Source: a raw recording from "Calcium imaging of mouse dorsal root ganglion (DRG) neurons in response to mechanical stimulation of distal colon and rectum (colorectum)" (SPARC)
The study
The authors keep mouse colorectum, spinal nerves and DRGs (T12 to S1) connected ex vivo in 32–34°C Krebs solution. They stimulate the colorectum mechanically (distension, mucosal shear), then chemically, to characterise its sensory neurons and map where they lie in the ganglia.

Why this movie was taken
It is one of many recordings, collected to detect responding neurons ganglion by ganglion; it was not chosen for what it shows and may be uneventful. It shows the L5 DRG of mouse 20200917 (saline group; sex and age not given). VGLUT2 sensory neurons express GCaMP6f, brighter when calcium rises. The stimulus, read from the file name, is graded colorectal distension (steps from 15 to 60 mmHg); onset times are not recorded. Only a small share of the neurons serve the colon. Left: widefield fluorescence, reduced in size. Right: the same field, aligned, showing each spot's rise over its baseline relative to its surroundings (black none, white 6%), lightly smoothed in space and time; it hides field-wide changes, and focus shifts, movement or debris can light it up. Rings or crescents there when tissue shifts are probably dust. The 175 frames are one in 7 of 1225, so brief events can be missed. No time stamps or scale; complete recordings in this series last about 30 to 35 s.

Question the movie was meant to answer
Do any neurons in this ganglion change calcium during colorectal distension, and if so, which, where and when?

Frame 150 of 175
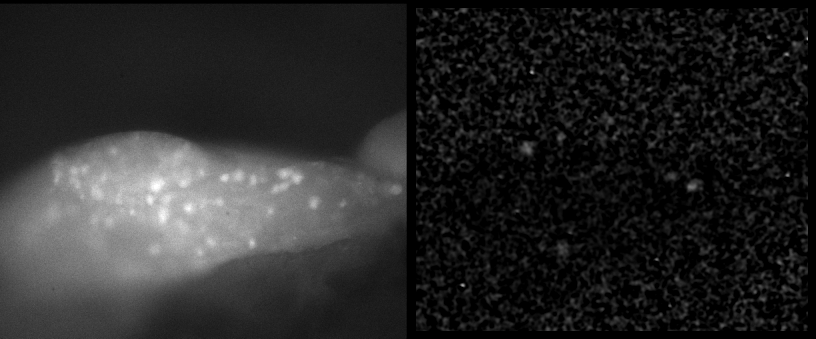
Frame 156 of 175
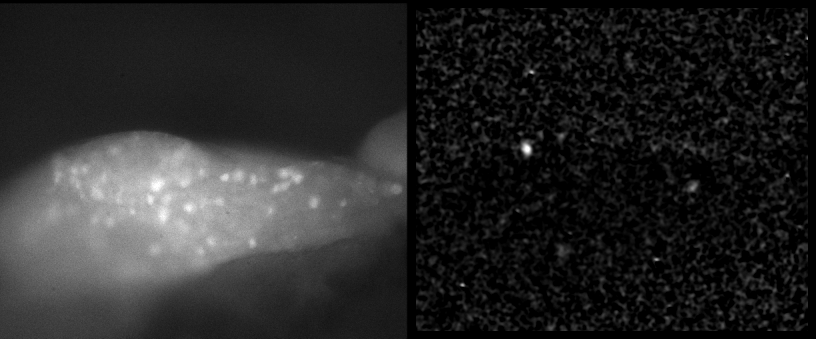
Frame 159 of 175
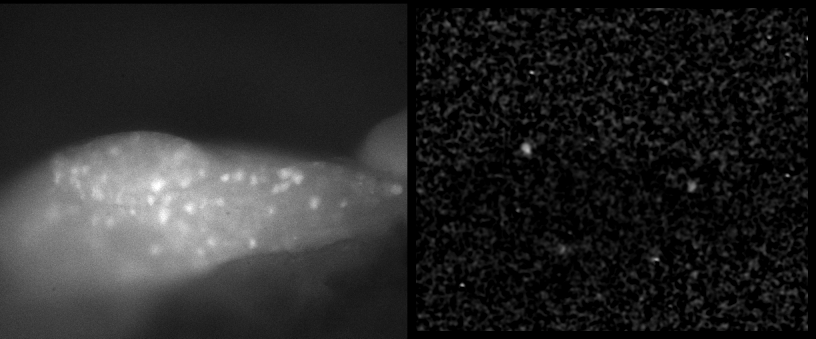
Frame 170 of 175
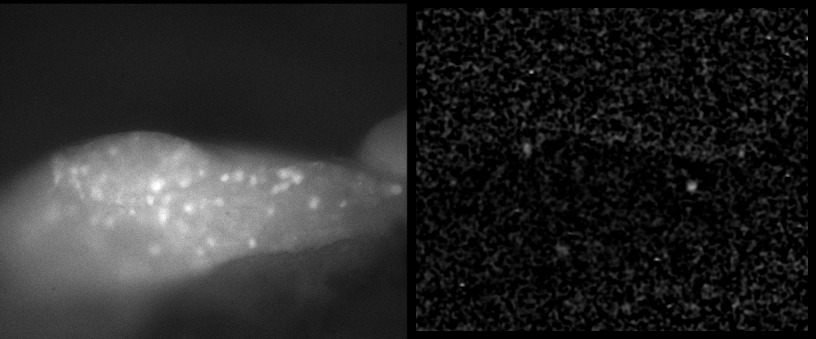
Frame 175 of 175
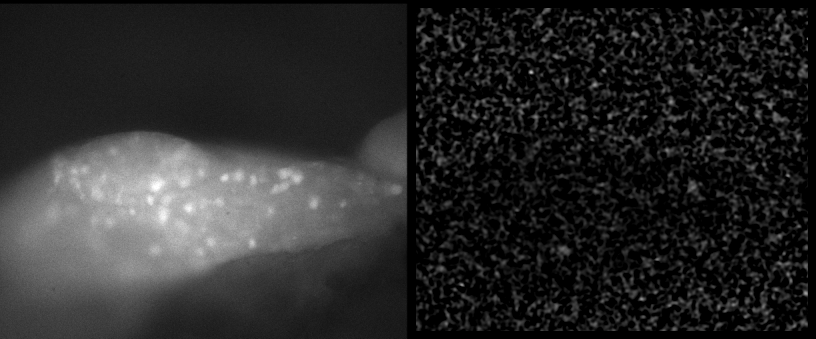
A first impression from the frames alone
One L5 neuron fires in two separate bursts late in the recording. Seen: a compact, soma-sized GCaMP6f rise is faint at frame 150 and near its maximum at 155-156. It falls at 159-160, is strong again at 165, weak at 170 and lost by 175; the notes put the two peaks at about 9% near frames 155 and 163. The glow stays in one place while neighbouring cells do not follow. Known: a fast rise and slower decay, repeated in one cell, fit spike-driven calcium entry and clearance. Inference: a high-threshold or late-recruited afferent, an afferent driven by gut contractions about 1.5 s apart, or spontaneous bursting. This is the only clear transient among dozens of labelled cells, and L5 is a ganglion where few colorectal afferents are expected.

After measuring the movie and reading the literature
Nerve cell fires only after distension apparently ends
In one recording of a mouse sensory ganglion connected to the colon, one barely visible nerve cell stays quiet through what look like four stretches of the bowel, then shows two or three calcium rises starting about four seconds after the last stretch appears to end; why is not known.

No pressure trace, repeat or unstimulated recording of this ganglion exists here, so neither the cause of this event nor a link to the colon could be tested. What follows concerns one cell and one episode.

The event itself is real. In the deposited panel, one soma-sized spot on the dome of the L5 ganglion, dim at rest, is flat for nearly 150 frames, rises to 9.2% at frame 155, dips to 3.1% at 160, rises to 8.1% at 163, gives a third, smaller peak (4.4%) at 168 and is near baseline by 175. None of 578 random tissue spots exceeds 2.8%. The footprint stays put, image shift is sub-pixel, and injected 4% transients were recovered 40 of 40. Keeping one frame in seven may hide further peaks but cannot create 20 raised frames in a row.

What changes is the timing. Distending the gut tugs the ganglion, leaving an accidental stimulus record: alignment borders and regional displacement show four plateaus, frames about 8-31, 40-64, 73-97 and 106-129. These match four 5-s pressure steps if the recording lasts about 35 s, and an L6 movie shows the same cadence clearly. The cell shows no clear rise in any of the four and starts about 20 frames (4 s) after the last. That argues against an afferent recruited by 60 mmHg. Assigning plateaus to pressures is inference.

Two drives remain about equal. The ganglion relaxes a second time near burst onset, clearly in one focal plane and barely in the other, and muscular afferents are known to respond to contraction. But this is a single coincidence of 0.2 pixel, and the separate peaks have no matching movement. A spontaneous event would fall in the post-stimulus period 27% of the time (48 of 175 frames), and L5 held only 7 of 791 colorectal afferents in an earlier study.

'Lyr2' is the same run at another depth, as the two-camera design predicts: not a replicate, and it neither confirms nor refutes. Among three other distension movies, only T12 has an excess of rises after the last plateau (3 in 12 frames against 0 in 38 before stimulation; two of those cells silent earlier), and those start almost at once. L6 shows no excess; the third distension movie and the shear movie are dominated by motion.

The nearest paper, PMC7991386, sorts neurons by responses during distension and shear; the portions read or searched describe no post-distension class. What is new is one correctly timed late response: sound as an observation, modest in interest, unexplained.

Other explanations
Spontaneous bursting unrelated to the colon: equally likely, about 40%. For: one episode in one record, 27% chance placement, and only 0.9% (7 of 791) colorectal afferents were in L5 in an earlier study. Against: nothing decisive. High-threshold or late-recruited afferent (reader's idea): needs a rise within a plateau; none clear in 0 of 4, including the largest; about 10%, viable if a step was unseen after frame 139 or steps are misassigned. Afterdischarge of a cell silent during the stimulus: a few percent, no support. Motion, focus or debris artefact: under 5%; centroid fixed, C1 returns to baseline while displacement persists, larger displacement at 106-129 gives under 1%. Lyr2 neither confirms nor refutes: its faint rise at the matched spot (correlation 0.37) lies within tissue noise. Contrary hints kept: the tail rim and lower edge correlate with C1's time course in a check's map, and dome-top x shift correlates at 0.70 over frames 137-175 in the main plane, probably because C1 itself lies in that window (Lyr2 gives 0.02).

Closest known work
Nearest: PMC7991386 (opened): same preparation, indicator and protocol; classifies responses during stimuli only. What is left as new is one L5 cell active only after the apparent last step. PMC6513768 (opened, passages): 791 colorectal afferents, 7 (0.9%) in L5, all high-threshold muscular; C1 does not behave so. It lists nifedipine in its dissection Krebs; a nifedipine search in PMC7991386 found none, so contraction is possible here but unproven. PMC6288476 (review, opened, passages): muscular afferents are activated by muscle contraction; same proposed drive, no post-distension DRG imaging in the passages read. PMC3791392 (opened, passages): stretch-activated calcium in mouse rectal afferent endings with muscle paralysed; differs in site and absence of contraction. PMC11017743 (opened, passages): spontaneous GCaMP6s transients in L4 DRG, increased in inflammation; supports the spontaneous rival, differs in being in vivo and somatic.

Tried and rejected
Lyr2 as independent repeat: rejected, simultaneous second plane. Lyr2 as optical confirmation of C1: inconclusive. Post-plateau cells in L6 as support: withdrawn, no excess over pre-stimulus frames or falls. Dust tracking mostly locked on the tissue rim; replaced by borders and regional displacement. Rim motion sharing C1's time course (a check map): regional displacement shows a sustained step, not two peaks. C2 and C3 as responders: drift, and a motion-locked step in a defocused cell with no such rise in the plane where it is sharp. A check split the vertical-layout movies wrongly and is discarded; redone in 18 and 23. The looser detector in the main movie is noise-limited.

